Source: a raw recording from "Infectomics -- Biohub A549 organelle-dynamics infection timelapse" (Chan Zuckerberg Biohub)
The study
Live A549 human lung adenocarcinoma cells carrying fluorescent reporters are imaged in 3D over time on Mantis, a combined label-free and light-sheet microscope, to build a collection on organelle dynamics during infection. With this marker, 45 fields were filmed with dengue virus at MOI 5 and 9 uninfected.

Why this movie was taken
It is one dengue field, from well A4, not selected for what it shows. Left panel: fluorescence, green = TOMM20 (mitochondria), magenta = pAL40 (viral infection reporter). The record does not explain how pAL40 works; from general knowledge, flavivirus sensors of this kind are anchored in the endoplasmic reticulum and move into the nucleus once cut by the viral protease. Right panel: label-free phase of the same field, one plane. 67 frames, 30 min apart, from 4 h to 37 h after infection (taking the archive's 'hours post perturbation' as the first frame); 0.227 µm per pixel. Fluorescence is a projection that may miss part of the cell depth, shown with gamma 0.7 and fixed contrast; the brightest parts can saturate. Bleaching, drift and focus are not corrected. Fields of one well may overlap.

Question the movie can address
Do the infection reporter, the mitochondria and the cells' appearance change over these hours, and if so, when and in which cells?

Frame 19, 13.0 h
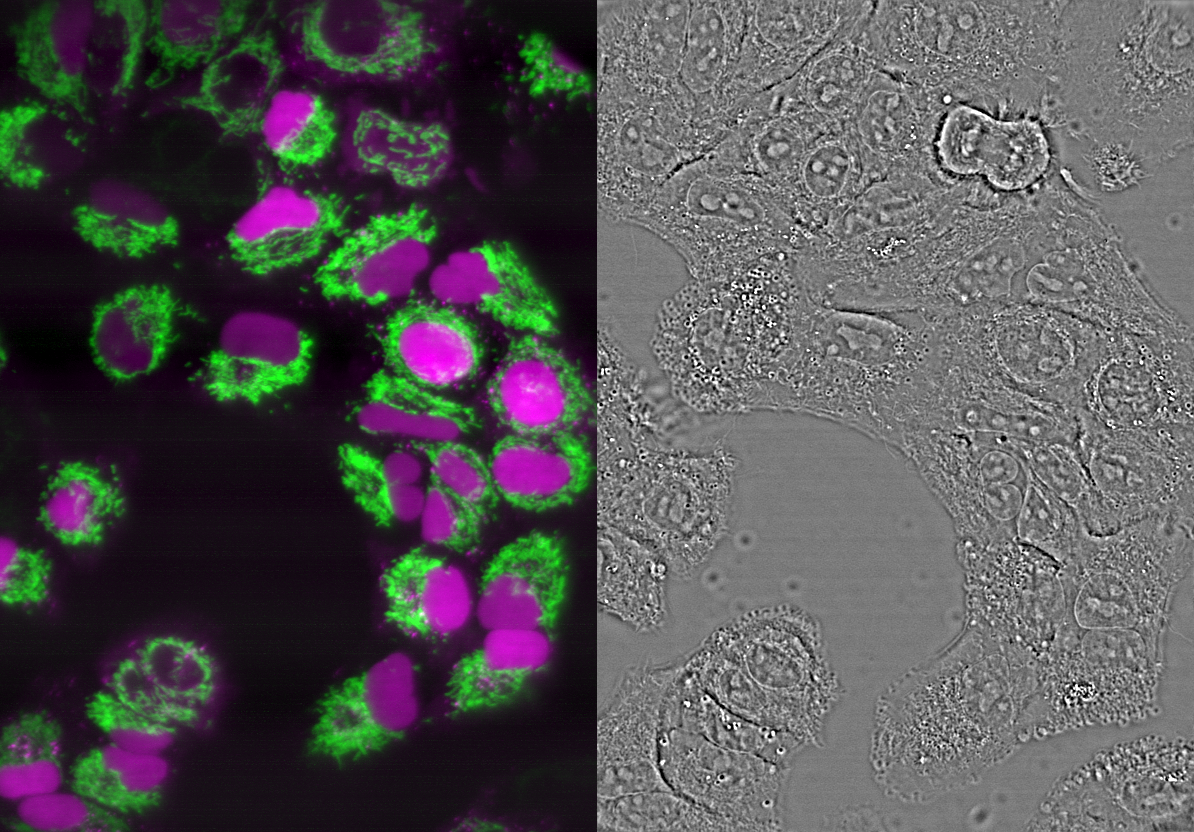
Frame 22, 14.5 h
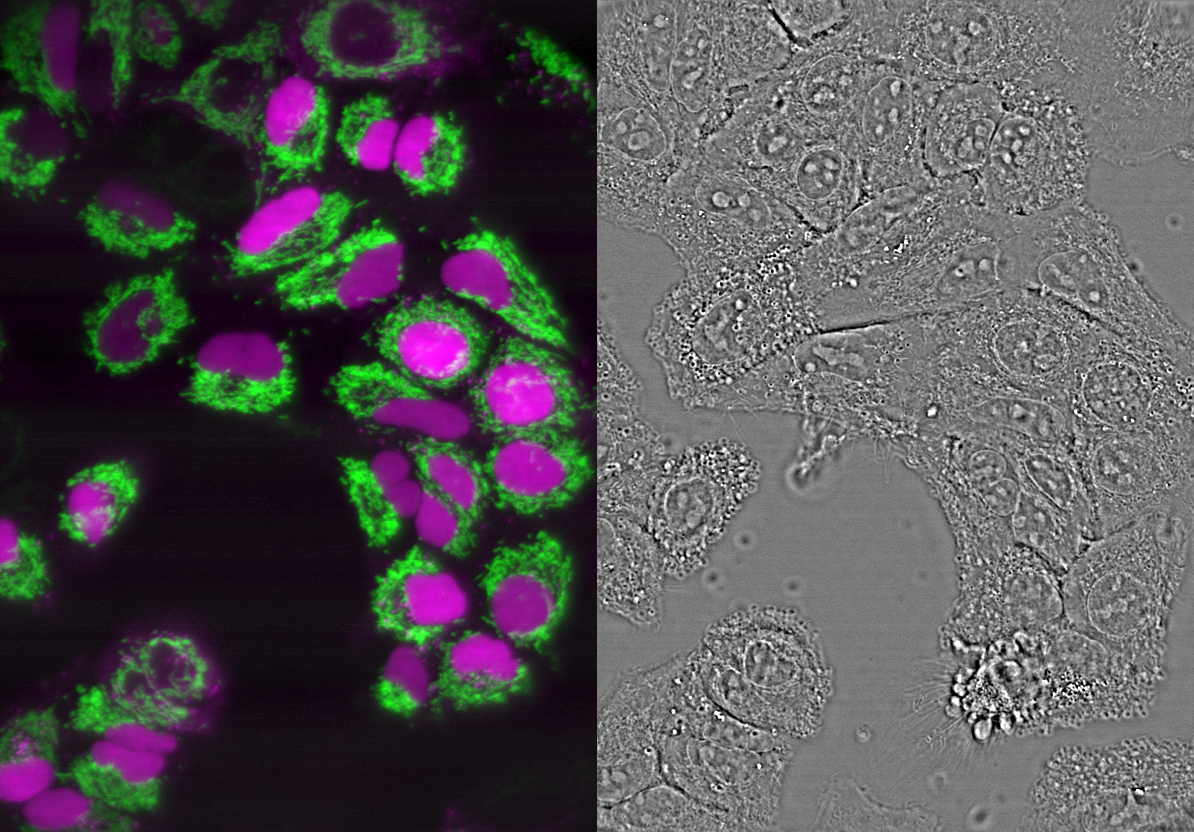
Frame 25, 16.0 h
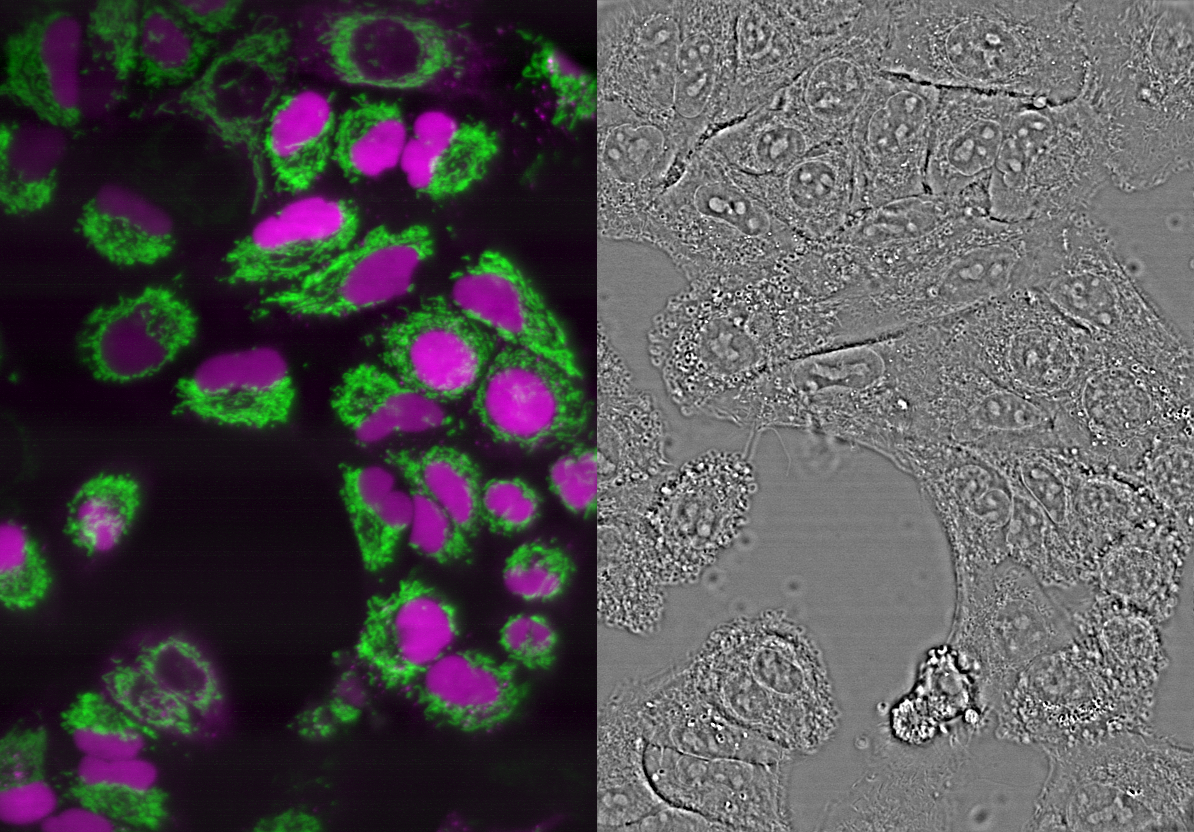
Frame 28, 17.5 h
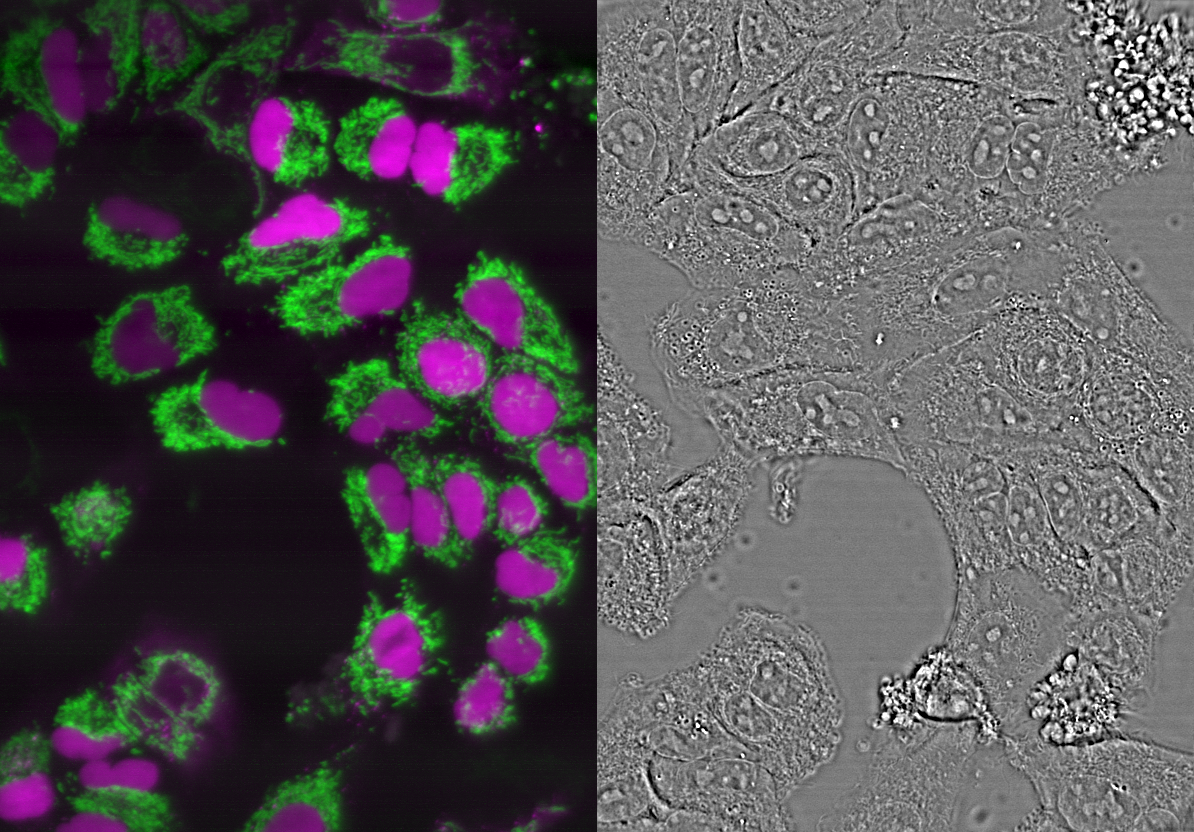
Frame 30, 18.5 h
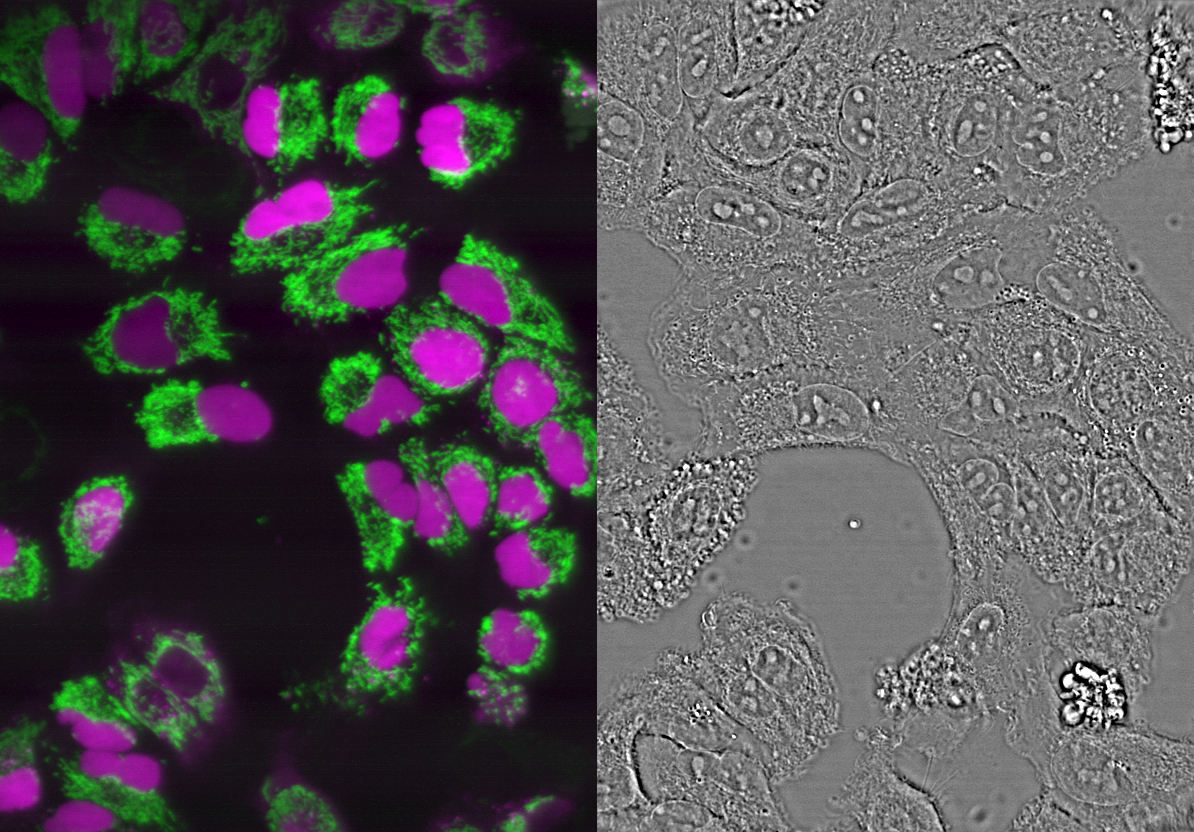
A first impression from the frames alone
A mitochondria-poor zone sits beside indented nuclei in strong-reporter cells. Seen: many nuclei are ringed by mitochondria at 4 h. Later, several strong-reporter cells have an eccentric, bean-, wedge- or bar-shaped nucleus pressed against a rounded mitochondrial ring with a darker centre, clear in the upper-right cell from about 22 h and in the top cells to 37 h. The notes describe lobed nuclei but not this neighbouring zone. Established: flaviviruses build perinuclear ER-derived replication sites, and Zika reorganises the cytoskeleton around its factories and can reshape nuclei. Inference: the dark centre may be a viral replication compartment displacing mitochondria and nucleus. The Golgi and centrosome, or ordinary post-mitotic polarity, are strong alternatives.

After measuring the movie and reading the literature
Mitochondria shift to one side in dengue-infected cells
In three filmed fields of dengue-infected lung cells, mitochondria lay on one side of the nucleus more often than in two uninfected fields, and in a few infected cells they formed a ring with a dark centre beside the nucleus, which resembles a known viral compartment but was not tested for virus.

The test that would identify the dark zone, staining for viral RNA, ER, Golgi and centrosome, cannot be run on these movies. Two parts of the first reading also came out against it: nuclei are not measurably more indented in infected fields, and one-sidedness does not follow reporter strength.

What is seen is narrower. At 4 h most cells in this field have mitochondria around the nucleus, though some are already one-sided. Later, a few cells carry a round mitochondrial mass with a dark middle beside an off-centre, sometimes bean-shaped nucleus. In two followed cells TOMM20 there is mostly below a quarter of the surrounding rim for about 15-18 h; the last upper-right reading, 0.64, does not fit. In shuffled mitochondria-only crops the clear ring appeared in 3 of 28 infected and 0 of 28 uninfected cells, all three in this movie.

The commoner change is one-sided mitochondria: 14 of 28 infected against 2 of 28 uninfected crops. That contrast was inflated because I had kept only readable control nuclei. Without that filter, low rim coverage occurred at 30 of 79 infected and 12 of 58 control positions, and mitochondria were displaced by 2.4 against 1.6 um. The direction holds in all three infected fields, but with five fields and one control well a density or well effect remains possible.

Not every infected cell changes. Two early strong-reporter cells stay round and ringed for about 20 h or more. The clearest ring cells are recent daughters, so division is a rival; yet two of two uninfected daughter pairs followed kept mitochondria around most of the nucleus for 13-15 h. Two pairs cannot settle it.

The geometry matches a published structure. Zika virus builds a toroidal ER compartment beside a bean-shaped nucleus, with centrosome and Golgi, and dengue 2 forms similar toroids by 48 h (PMC8699624). In A549 cells West Nile virus draws mitochondria onto a one-sided replication cluster (PMC13288479). A viral compartment is thus a reasonable inference for the few ring cells, and it overlaps with the Golgi/centrosome alternative, since the centrosome sits in the published toroid's core. The projection may omit part of the cell's depth, so a partly geometric dark centre is not excluded without the 3D stack.

The record has no paper. What remains new is modest: a live mitochondrial view of a known kind of reorganisation in dengue-infected A549 cells, with its cause and contents untested.

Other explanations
1. Golgi/centrosome zone without virus (about 0.3). For: uninfected one-sided cells are common enough (12 of 58 with low coverage), with bean-shaped nuclei too. Against: less frequent than in infected fields. Compatible with the viral reading, because the published toroid has a centrosome in its core.
2. Post-mitotic polarity (about 0.1 alone). For: clear top cells are recent daughters, and two early reporter cells not seen to divide stay ringed. Against: 2 of 2 uninfected daughter pairs followed keep mitochondria around most of the nucleus for about 13.5 and 15 h, though one nucleus becomes wedge-shaped. Matching all daughters by time since division was not done: automatic mitosis detection failed.
3. Density, spreading or well difference (about 0.15). The control fields are fuller and come from one well; not excluded.
4. Projection or processing. The projection may miss cell depth, so mitochondria above or below could be absent and a dark centre could be partly geometric; this cannot be excluded without the 3D stack. Its lasting about 15-18 h in moving cells argues against noise. Bleaching does not move mitochondria, and rim-normalised values limit its effect. No frames were averaged.

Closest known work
Nearest: PMC8699624 (passages opened). ZIKV gathers ER into a compartment beside the nucleus, toroidal in 60% of infected SNB19 cells at 24 h, with a concave bean-like nucleus, associated centrosome and Golgi; DENV-2 forms similar toroids, mature at 48 h (their Fig. 1g by caption). Same: position and ring geometry. Different: fixed cells, ER and viral stains, another line, no mitochondria in the passages read.
PMC13288479 (passages opened): in A549, WNV and ZIKV replication vesicles cluster on one side of the nucleus at the MTOC; by 30 h most mitochondria condense onto the WNV cluster. Same: A549, one-sided mitochondria. Different: WNV, fixed; mitochondria colocalise with the cluster rather than ring a dark core.
PMC10754076 (passages): perinuclear replication compartments by live ER imaging, ZIKV and DENV.
PMC13517270 (passages): ZIKV NS3 makes a similar structure.
PMC12968617 (passages): DENV-2 compacts vimentin near viral Env by the nucleus.
PMC9640912 (passages): a reporter of the same general type; perinuclear ER signal rises with DENV.
PMC10766649 (passages): ZIKV, cytoskeleton and SUN2.
Left as new: only a live mitochondrial view in dengue-infected A549 cells, with few rings.

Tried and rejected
Hole depth and area as a zone detector: uninformative, because unsegmented control nuclei count as holes. Nuclear solidity: no difference, though edge methods differ between conditions and split bar-shaped infected nuclei were dropped. Automatic mitosis detection: 1759 and 2166 false-laden hits, abandoned. Reporter accumulation in the zone: none seen. Reporter strength as predictor: no correlation. Contour selection as the whole cause of the one-sidedness: rejected by a check, but it inflated the effect.

